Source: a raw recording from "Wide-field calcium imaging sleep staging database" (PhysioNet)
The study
The collection holds GCaMP recordings of 12 mice at 16.81 Hz, divided into 10 s epochs that the authors scored as wake, NREM sleep, REM sleep or artefact. It links cortex-wide activity to scored state.

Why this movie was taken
It is one minute of one recording from mouse Ms10, among many similar ones, and was not chosen for what it shows. The authors scored all six 10 s epochs as awake. It is live widefield imaging of the whole dorsal cortex; single cells are not resolved. GCaMP reports calcium: mid-grey is baseline, white +3.2%, black -3.2%, with one contrast for the whole movie. Outside the brain is black. The front of the brain appears to be up. There is one panel, with no region labels. The 504 frames span 0 to 60 s (about 0.12 s each); each averages 2 recorded frames and is enlarged 4-fold. The whole-brain mean appears to have been removed, so changes shared by the whole cortex are hidden and regions can look opposed. Scale is not recorded; no stimulus or treatment is mentioned, and the exact genotype is not given.

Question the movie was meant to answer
How does relative calcium signal vary across the dorsal cortex and over time during this minute, and does its pattern change between epochs?

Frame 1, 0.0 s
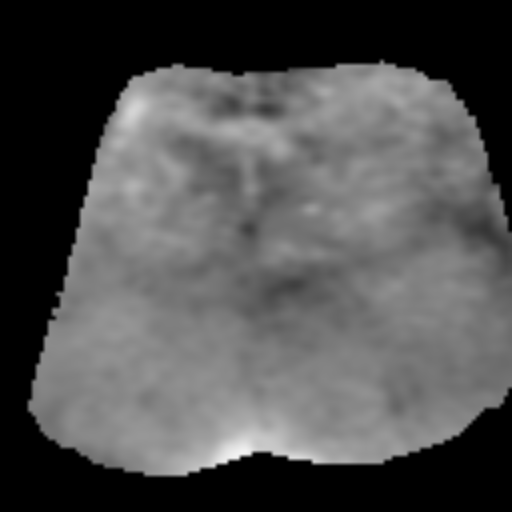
The dorsal cortex of an awake mouse is at work here, both hemispheres seen together: by general mouse anatomy, frontal and motor areas lie anteriorly, somatosensory areas laterally, retrosplenial cortex along the posterior midline and visual areas behind. When neurons fire, calcium enters through voltage-gated channels and synaptic receptors, and GCaMP brightens as it binds it. Each point therefore pools many cell bodies and, largely, the dendrites and axons around them. In other awake mice, thalamic input, callosal links and neuromodulators recruit such areas in shifting, often bilateral patterns, especially with movement. This minute probes how that balance changes within scored wakefulness.

At this instant most of the cortex sits near baseline, with no area strongly recruited relative to the rest. Because the shared signal has been removed, this does not mean the cortex is quiet. Relative calcium is low in a lateral strip of one hemisphere, probably near lateral somatosensory cortex, without a clear match opposite, and in a patch beside the midline. The strongest signal hugs the posterior midline edge, where large venous sinuses and tissue beyond the cortex make a neuronal source uncertain. Fine streaks along the anterior midline probably follow vessels, through blood absorption or slight brain motion. One frame cannot separate these possibilities.

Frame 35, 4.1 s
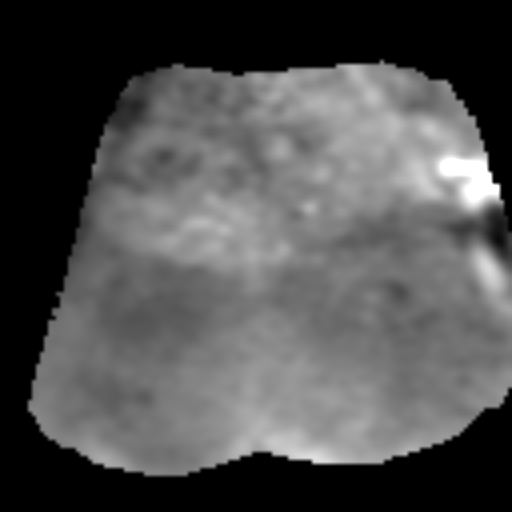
Sensorimotor cortex in both hemispheres gains calcium relative to posterior cortex, probably as the mouse begins a movement or shifts its body, though behaviour is not recorded here. By 0.7 s a band across the middle of both hemispheres, near the expected motor and limb somatosensory areas, rises and then persists unevenly, about +0.4 to +0.8% near the midline on one side but mostly +0.1 to +0.3% on the other. The cortex behind it is relatively lower on both sides by 4.1 s. Thalamic input and callosal axons could recruit both sides together. With the shared signal removed, the posterior neurons need not have fallen silent. The band's fixed bright specks suggest that vessels or slight brain motion contribute.

One lateral margin, on the side where the band is weaker, behaves differently: a deep low grows from 2.0 to 3.3 s, then a saturated high appears beside it by 4.1 s. This sharply paired reversal fits tissue movement or an obstruction at the edge better than neuronal firing, so the low strip I placed near somatosensory cortex may also be non-neuronal. The opposite anterolateral edge darkens too, by about 1% at 4.1 s, so the disturbance is not confined to one side. The posterior midline signal roughly halves by 1.2 s and partly recovers by 2 s, its source still unclear.

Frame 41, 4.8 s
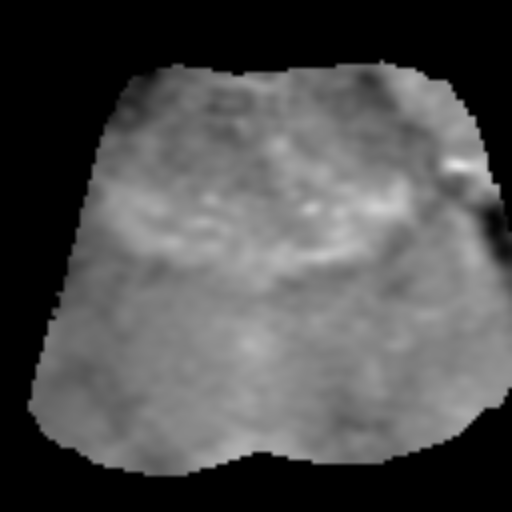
Sensorimotor cortex shifts from lopsided to nearly mirror-image recruitment. At 4.1 s its raised band was clearest in the hemisphere opposite the disturbed margin. That side dips slightly by 4.3 s, then both sides climb together to 4.8 s, more steeply on the side that had been weaker (from about zero to +0.7% near the midline and +1.0% laterally), where the band ends as a curved strip with a sharp posterior border. Frontal cortex, already low opposite, turns slightly low on the disturbed side as well. The posterior lows fade and a narrow strip between them along the midline is raised, so the contrast now separates sensorimotor from frontal cortex more than from posterior cortex.

A common thalamic input, callosal exchange or a movement using both sides of the body would produce such a shared rise; callosal signals cross within tens of milliseconds, faster than the 0.12 s between images. The saturated margin signal shrinks to a thin streak by 4.4 s, just as the strip emerges. Through mean removal that would lift the rest of the cortex by only about 0.1%, too little to unmask the band, but tissue moving at the same moment could still sharpen it. The streak and its adjoining low stay in place, still favouring a non-neuronal source there.

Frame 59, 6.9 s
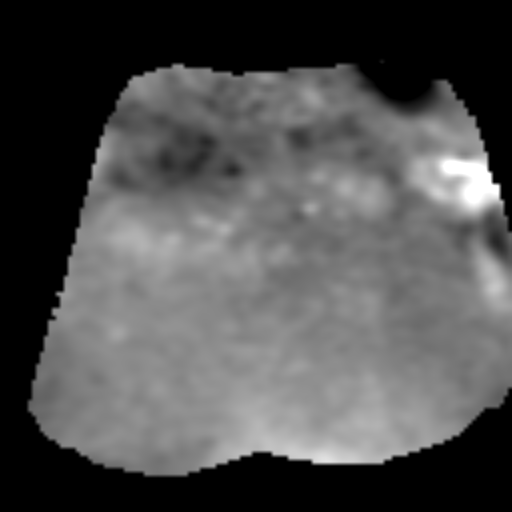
Sensorimotor cortex reaches the height of this bout and then disengages. Its raised band joins across the midline and peaks at about +1.0% beside the disturbed margin from 5.0 to 5.7 s and +1.5% opposite at 5.7 s, then fades over about a second to scattered patches by 6.9 s, losing its curved posterior strip first in the hemisphere beside the disturbed margin. Input from thalamus, callosum or moving limbs is probably waning while calcium is pumped out of the neurons and unbinds from GCaMP.

Frontal, probably motor, cortex falls steadily from 4.8 s, most deeply in the opposite hemisphere, where it reaches -1.3% by 6.4 s, with smaller lows across the midline. Firing there may have dropped, but blood volume rising after activity can also darken fluorescence, and the low's mottled texture leaves that open. In an earlier Washington University study at the same frame rate haemoglobin absorption was corrected (PMC5648115); whether that was done here is not stated.

The margin high returns and saturates while the band is still present on both sides. A rounded, saturated low also grows at the anterior edge on that side, more like an obstruction or tissue shift than neural inhibition, and the opposite edge darkens to -1.6% around 5.5 s. The posterior midline edge brightens again from about 5.2 s, its source still uncertain.

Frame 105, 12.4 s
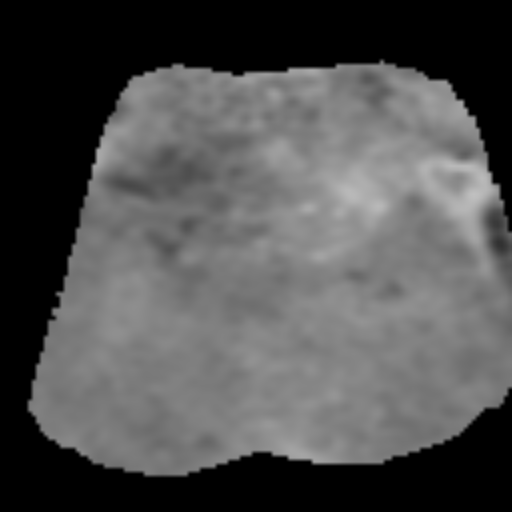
Sensorimotor cortex settles into a weaker, lopsided state. In the hemisphere opposite the disturbed margin its raised band is gone by 9.4 s and becomes a low of its own at 11.8 s (about -0.6% near the midline, -0.9% laterally), as the frontal low there extends back into it; it is recovering by 12.4 s. A patch on the disturbed side stays modestly high, mostly +0.3 to +0.6%, to 12.4 s. Frontal cortex opposite remains relatively low, shallowing from -1.2 to about -0.4%. Differences lasting seconds outlive typical GCaMP decay, so input to the two sides probably stays unequal; slow blood-volume changes could also contribute. The pattern does not switch abruptly across the 10 s epoch boundary, consistent with continued wakefulness.

The rounded anterior low mostly clears by 8.7 s. The margin high stays strong until 11.9 s, then collapses to a pale outline by 12.4 s as the posterior midline edge also dims, suggesting a shared movement or vascular cause. A faint, straight-edged sensorimotor border appears on the disturbed side at that moment. A movement that both recruits cortex and shifts tissue would fit, since a change at the margin alters the rest of the cortex only slightly through mean removal.

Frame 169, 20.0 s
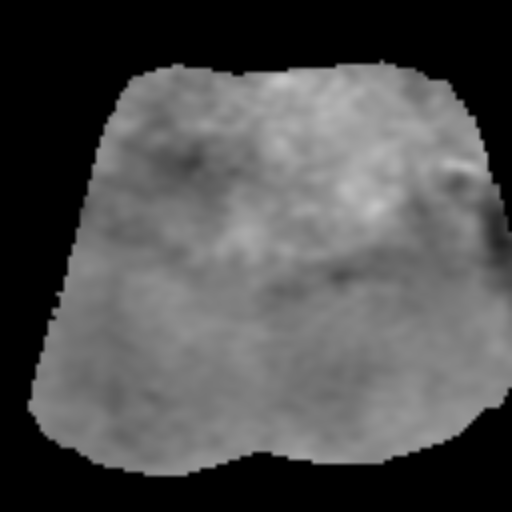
Frontal cortex on the disturbed side gains calcium while sensorimotor cortex first falls, and only then do the two form one broad territory. The frontal part brightens from about 15 s to +0.9% at 16.7 s, as the sensorimotor band drops to -0.3 to -0.9% in both hemispheres. Sensorimotor cortex on the disturbed side recovers from 17.2 s; by 18.8 s it and frontal cortex are jointly high, and they remain so at 20.0 s, when medial sensorimotor cortex opposite also begins to join. Prolonged motor-related or arousal input probably sustains this, yet opposite frontal cortex stays low, so the drive is neither bilateral nor uniform.

Posterior cortex is less involved. A narrow low running from the margin along the back of sensorimotor cortex to the midline at 16.2 s looks vascular or structural. At 18.7 s broader paired lows flank a relatively raised midline, matching parietal and visual areas, but they are shallow (about -0.3%), last roughly half a second, and coincide with a jolt at both lateral edges. They may be a brief neuronal event tied to a movement, or the movement itself.

The margin and posterior midline edge brighten together near 13.7 and 17 s, then weaken, strengthening a shared non-neuronal cause. The midline edge falls from +1.8% at 16.9 s to about +0.2% by 20.0 s.

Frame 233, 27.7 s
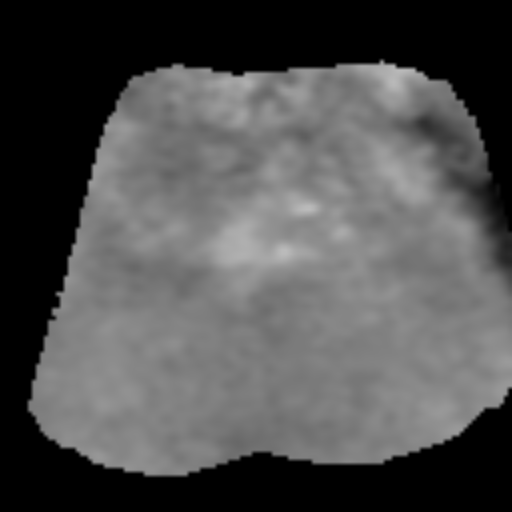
Sensorimotor cortex returns to bilateral recruitment, ending the one-sided frontal episode. By 21.4 s that territory contracts to a sensorimotor focus beside the disturbed margin; by 22.5 s both sides are raised. Posterior somatosensory areas rise briefly on both sides at 22.9 s (about +0.4 to +0.5%), then by 23.9 s the sensorimotor band joins across the midline, peaking at +1.3% opposite at 24.3 s, while frontal cortex falls on both sides. This repeats the opposition near 5.5 s, perhaps because limb-related thalamic and callosal input engages sensorimotor areas while frontal drive wanes; delayed blood volume remains possible.

The partnership reverses around 26.2 to 26.4 s: frontal cortex recovers, most strongly opposite, while broad paired lows of about -0.6% appear behind the sensorimotor band. This lasts only about a second, yet frontal neurons thus seem able to oppose sensorimotor cortex or to join it against parietal-visual areas, all within scored wakefulness. By 27.7 s the posterior lows fade and mainly a medial sensorimotor patch persists.

The balance has also shifted more lastingly across the 20 s boundary. The band now averages about 0.7% above posterior cortex, against 0.2% in the first 20 s, and the posterior midline edge has gone from high to low. The change builds over several seconds, so an arousal or postural shift, or slow drift, could explain it better than a state switch.

Bright specks near the midline stay fixed, so they are probably vessel-related. The margin low saturates at 26.4 s and then extends forward along the edge, still suggesting tissue movement or obstruction.

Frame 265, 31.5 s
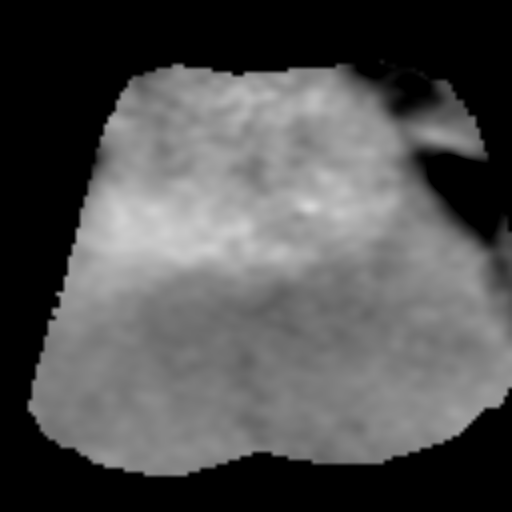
Sensorimotor cortex fades and is then recruited again, most strongly in the hemisphere opposite the disturbed margin. Its medial patch peaks at 28.3 s while opposite frontal cortex ahead of it is low, then weakens by 29.6 s as a frontolateral patch on the disturbed side rises. From 30.2 s the band rebuilds, spreading laterally by 30.9 s, and by 31.5 s it reaches +1.0 to +1.6% opposite and is weaker on the disturbed side. The frontal low clears and posterior cortex is relatively lower, repeating the front-versus-back alliance. This build-up over more than a second shows no abrupt switch at the 30 s epoch boundary.

The anterior edge darkens gradually from 30.2 s, and the margin then plunges between 31.1 and 31.5 s into a sharp-edged, saturated low, too abrupt and deep for neuronal silencing. Its core averages roughly 5% below baseline, far short of a complete blockage, so a shadow or tissue shift is as likely as an opaque limb, although ratio processing could hide part of a shadow. If a forelimb on that side is moving, its crossed pathways would favour the opposite sensorimotor cortex, as seen. Mean removal lifts the remaining cortex by only about 0.3%, and could not produce a band. A dark posterior midline line flickers between neighbouring images from 31.1 s, too fast to be neuronal silencing.

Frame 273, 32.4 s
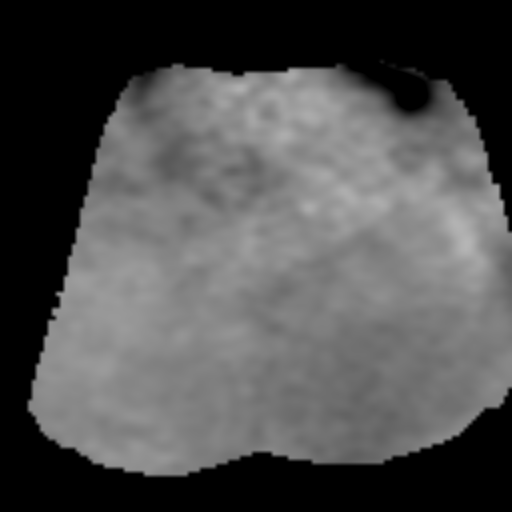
Sensorimotor cortex opposite the disturbed margin disengages within about a second, while the disturbed side has its own brief recruitment. Frontal and lateral sensorimotor cortex there brighten most at 31.8 s (about +0.9 to +1.3%), as the opposite band begins to weaken and frontal cortex ahead of it turns low. A movement passing from one limb to the other could produce this order, but both lateral edges change at the same moment, so tissue movement may contribute. By 32.4 s the contrast of both bands has largely flattened, a decline slow enough for calcium clearance and GCaMP unbinding. The posterior low lingers longest on the disturbed side, so the front-versus-back contrast does not end symmetrically.

The margin low shrinks from 31.8 s and is nearly gone by 32.3 s, better fitting something moving away, possibly a lowered limb, than neurons recovering. The opposite edge also darkens, from about +0.8 to -1.0%, between 31.2 and 31.8 s, so the disturbance involves both sides and the crossed-limb idea is less secure. The rounded anterior low stays saturated. A lateral strip remains raised after the disturbance clears; it could be lateral somatosensory cortex or residual tissue movement. The dark midline line, seen again at 31.6 s, is too brief and vessel-shaped to read as neuronal silencing.

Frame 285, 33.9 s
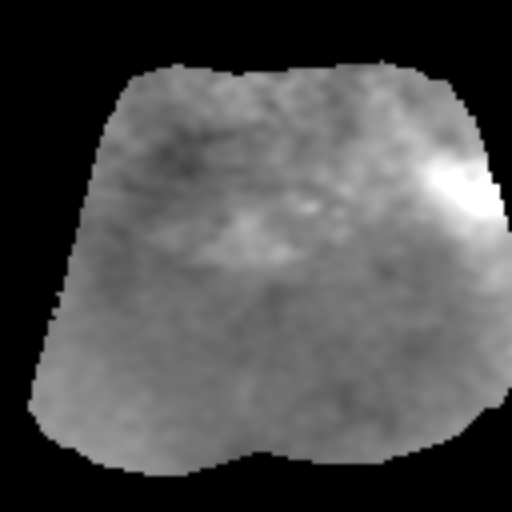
Medial sensorimotor cortex opposite the disturbed margin is recruited again, but more locally than in the last bout. A patch beside the midline emerges at 32.9 s, is clear by 33.2 s and persists to 33.9 s, while frontal cortex ahead of it falls. The position suggests trunk or hindlimb areas, perhaps driven by a postural adjustment. The patch grows after the margin low has gone, so a raised limb there cannot be its only trigger.

The disturbed margin rebounds from 32.7 s and saturates from 32.9 s, as the anterior low shrinks and disappears by about 33.6 s. Lateral somatosensory neurons could contribute, but the intensity, edge position and lack of an opposite match still favour tissue movement. The posterior midline edge does not brighten with it this time, weakening the shared cause I proposed. Posterior cortex dims on both sides to about -0.4 to -0.5%. Removing the mean lets the bright margin push other areas down by nearly 0.2%, which accounts for less than half of that, so posterior activity probably does fall relative to the rest. The patch rises despite that offset.

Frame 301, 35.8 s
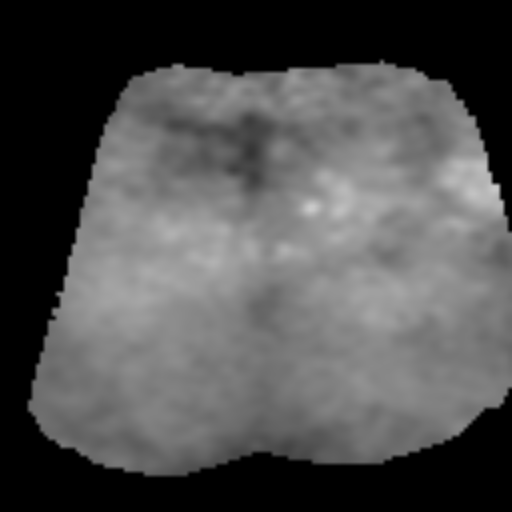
Cortical balance shifts from front-over-back to a more even state, with parietal and posterior somatosensory cortex joining the sensorimotor band. The medial patch opposite the disturbed margin is weaker at 34.5 s, but sensorimotor cortex then strengthens on both sides, to about +0.6 to +0.7% by 35.5 s, while frontal cortex on the disturbed side stays mildly raised only until about 35.2 s. Paired posterior lows lift from 35.0 s, becoming broad, weak highs on both sides by 35.8 s. Callosal and thalamic input, perhaps as a movement ends, could recruit these areas together. The margin signal fades over the same interval, but mean removal accounts for only about 0.15% of a rise of nearly 1%; the still-low posterior rim also argues against a purely uniform offset.

A branched low deepens along the anterior midline and crosses opposite frontal cortex, from 34.2 s to its darkest around 35.5 to 35.8 s. Its shape suggests veins holding more blood after the recent bouts, or slight brain motion, rather than silenced neurons. It resembles the brief streak at 31.6 s but builds for over a second, favouring a slow vascular component.

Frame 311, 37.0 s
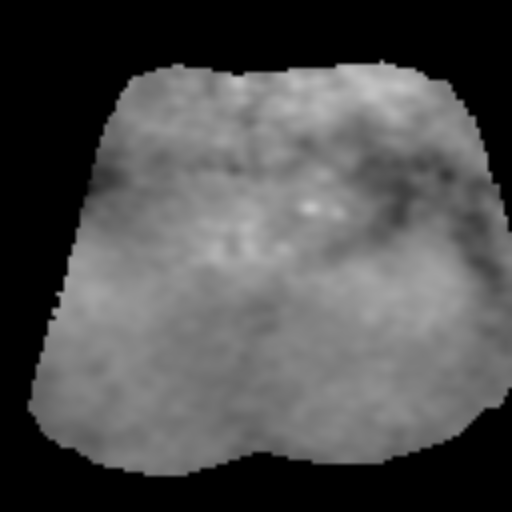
Posterior somatosensory cortex, perhaps including whisker areas, stays engaged on both sides while frontolateral cortex falls relative to it. The paired posterior highs are clearest from 36.0 to 36.4 s and last as weaker lateral patches at 37.0 s, perhaps sustained by thalamic sensory input and callosal exchange; whisking is possible but unseen.

On the disturbed side, frontolateral cortex dims from 36.4 s and deepens sharply by 37.0 s into a branched low curving toward the margin, whose high has vanished. A smaller lateral low appears opposite, so forelimb or face motor-sensory areas may be losing drive on both sides; because it sits at the edge, movement of both margins is at least as likely. The branching, stronger on the side whose frontal cortex was raised until about 35.2 s, also fits delayed blood filling, though the final rapid deepening suggests tissue movement contributes. The anterior frontal rim rises, so frontal cortex is not dimming as one unit.

The anterior midline low largely clears by about 36.5 s, faster than blood usually drains, which weakens my slow-vascular reading and makes brief motion more plausible.

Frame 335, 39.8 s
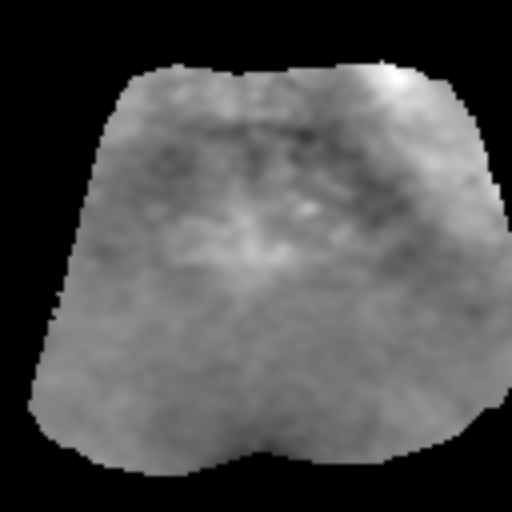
Sensorimotor activity contracts from a broad band shared with posterior somatosensory cortex to a focus near the midline, while frontal cortex falls relative to it. At 37.5 s both hemispheres are raised through this band; the lateral and posterior parts fade by 38.9 s, leaving a medial patch that leans toward the side opposite the disturbed margin. Sensory input to lateral areas is perhaps waning while trunk or hindlimb areas stay driven. The frontal low deepens to about -1% on the disturbed side by 38.2 s and is evident, but shallower, opposite by 39.4 to 39.8 s, repeating the frontal-sensorimotor opposition. Slow blood filling may contribute, and the thin line crossing frontal cortex looks vascular.

A sharp, saturated low at the disturbed margin, present from 37.1 s, is largely gone by 37.9 s, so the lateral deepening I noted at 37.0 s was probably the start of this movement or obstruction. The opposite edge darkens at the same time, to -1.7% at 37.3 s, and recovers more slowly, pointing to a movement of the whole head or body rather than of one limb. The frontal low outlasts it and needs another cause. From 38.4 s a broad anterolateral high grows on the disturbed side only; neurons could contribute, but its margin position still suggests tissue movement.

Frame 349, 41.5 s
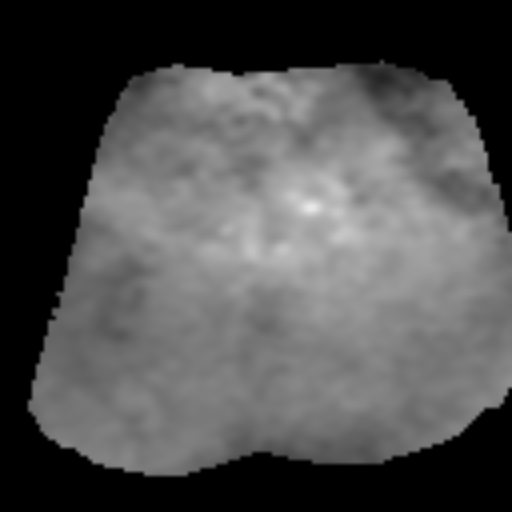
Sensorimotor cortex broadens again from its midline focus, and the disturbed side shifts from frontal low to joining it. The frontolateral low there mostly lifts between 40.1 and 40.7 s, while a band spans both hemispheres and posterior cortex falls, most clearly opposite. Renewed thalamic and callosal drive, perhaps with a new movement, would explain this return to the front-over-back pattern. The low clears too quickly for slow blood drainage, so reduced firing or motion now seems likelier than the blood filling I suggested. The fading margin high could lift other areas through mean removal, but not while posterior cortex drops.

By 41.5 s the band loosens and the raised territory on the disturbed side reaches posterior somatosensory cortex, while a lateral low remains opposite. The margin itself turns from high to streaked low by 41.3 s, again suggesting tissue movement. The anterior midline line fades, as a vessel shifting slightly might. This gradual handover resembles earlier bouts, so crossing the 40 s epoch boundary brings no distinct new pattern.

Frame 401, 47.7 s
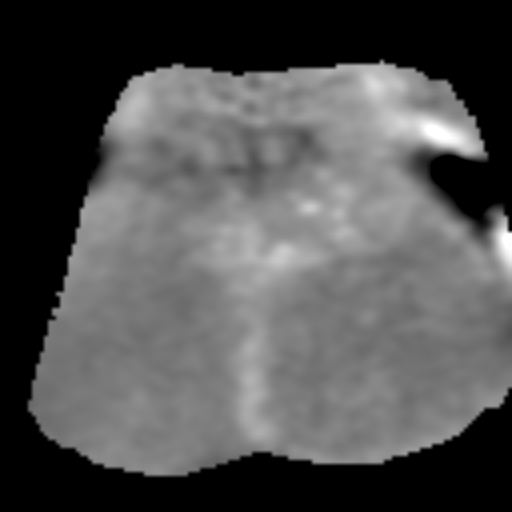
Sensorimotor cortex passes from diffuse engagement to a defined bout, then contracts toward the midline. The broad rise at 42.6 s coincides with a saturated margin low; mean removal turns that into about +0.2% elsewhere, nearly half of the +0.5% in posterior cortex but only a small part of the band's +1.0 to +1.4%. At 44.6 s, with that low nearly gone, a curved band opposite the disturbed margin stands out while posterior cortex falls on both sides. Thalamic and callosal drive during movement could produce this front-over-back pattern; a limb covering the margin at that moment is not required. Medial sensorimotor cortex on the disturbed side then becomes the stronger partner, +1.1% from 45.1 to 45.8 s, and both sides weaken by 46.6 s.

The margin low saturates again from 45.4 to 46.2 s and from about 47 s, consistent with repeated limb movements such as grooming, though these are unseen. The opposite edge also darkens at 42.6 s (-1.7%) and 47.7 s (-0.9%) but hardly at 45.8 s, so the two margins are disturbed together only on some occasions.

At 47.6 to 47.7 s a narrow posterior midline stripe appears abruptly. Retrosplenial neurons could contribute, but its shape, its speed and the simultaneous bright margin favour the sagittal sinus or motion. The branched frontal low also looks partly vascular.

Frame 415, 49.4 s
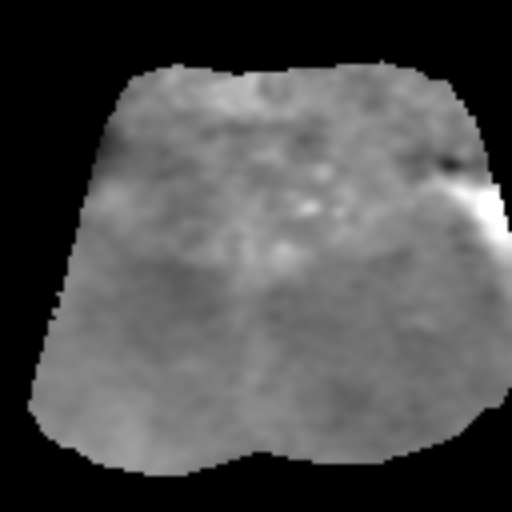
Sensorimotor cortex is briefly recruited again as a weak band on both sides. It spans the midline by 48.8 to 49.1 s (about +0.4 to +0.9%) and weakens at 49.4 s, while posterior cortex is low behind it, most clearly opposite, repeating the front-over-back balance. Thalamic drive or feedback from moving limbs could produce this, with GCaMP smoothing the response, but the margin low at 48.8 s lifts the rest of the cortex by nearly 0.2% through mean removal and so adds to it.

The event just before it is probably not neuronal. At 48.6 to 48.7 s a thin bright line runs unbroken from the margin high, along the back of sensorimotor cortex on the disturbed side to the midline, and then straight back along the midline, for about a quarter of a second. The narrow dark low at 16.2 s followed nearly the same path, so a fixed structure appears able to reverse sign, most likely a large vein joining the sagittal sinus, or a skull suture, revealed by brain movement. A retrosplenial source for the midline stripe is therefore less likely, and part of the band's sharp posterior border on this side may also be structural.

The margin low retreats by 48.3 s, returns by 48.7 s and nearly vanishes by 49.4 s. The opposite edge lightens by 48.2 s and darkens again by 48.7 s, but then stays near -1%, so a movement affects both sides without the two edges remaining in step; bilateral grooming strokes are one possibility. The branched frontal low also fades, returns by 48.6 s and weakens again, too quickly for slow blood filling.

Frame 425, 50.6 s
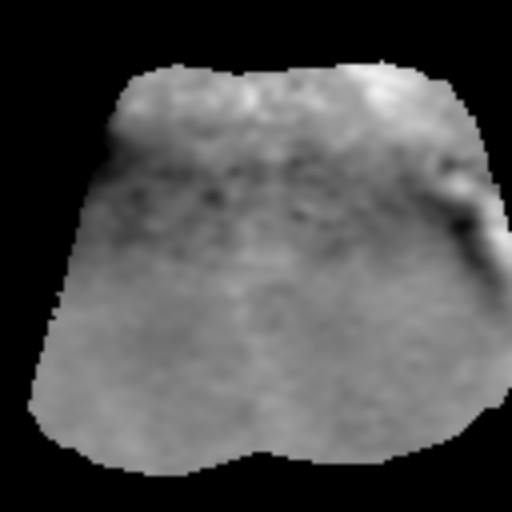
Frontolateral cortex opposite the disturbed margin loses relative activity first, and sensorimotor cortex on both sides then briefly becomes the low zone, reversing the front-over-back balance. The opposite low starts at the lateral edge, which has reached -1.9% by 49.9 s, and spreads medially, so that frontal cortex there is about -1% from 50.1 s. The sensorimotor band collapses across both hemispheres only at 50.5 to 50.6 s, to roughly -0.4 to -0.8%, as the frontal rim rises. Motor-related drive may be ending on the opposite side while calcium clears, but a low that enters from a strongly disturbed edge could also be tissue movement. Posterior cortex evens out from about 50.0 s, but mean removal could lift it as the band darkens.

Movement probably accounts for the final collapse. Within the two images at 50.5 and 50.6 s the margin high shrinks to a thin rim with a dark band inside it, faster than blood would usually fill vessels. The medial specks dim with the band without changing position, and dark specks appear across it, which fits vessels in a slightly shifting brain. The change straddles the 50 s epoch boundary and is fastest after it, so it does not mark a clean state switch.

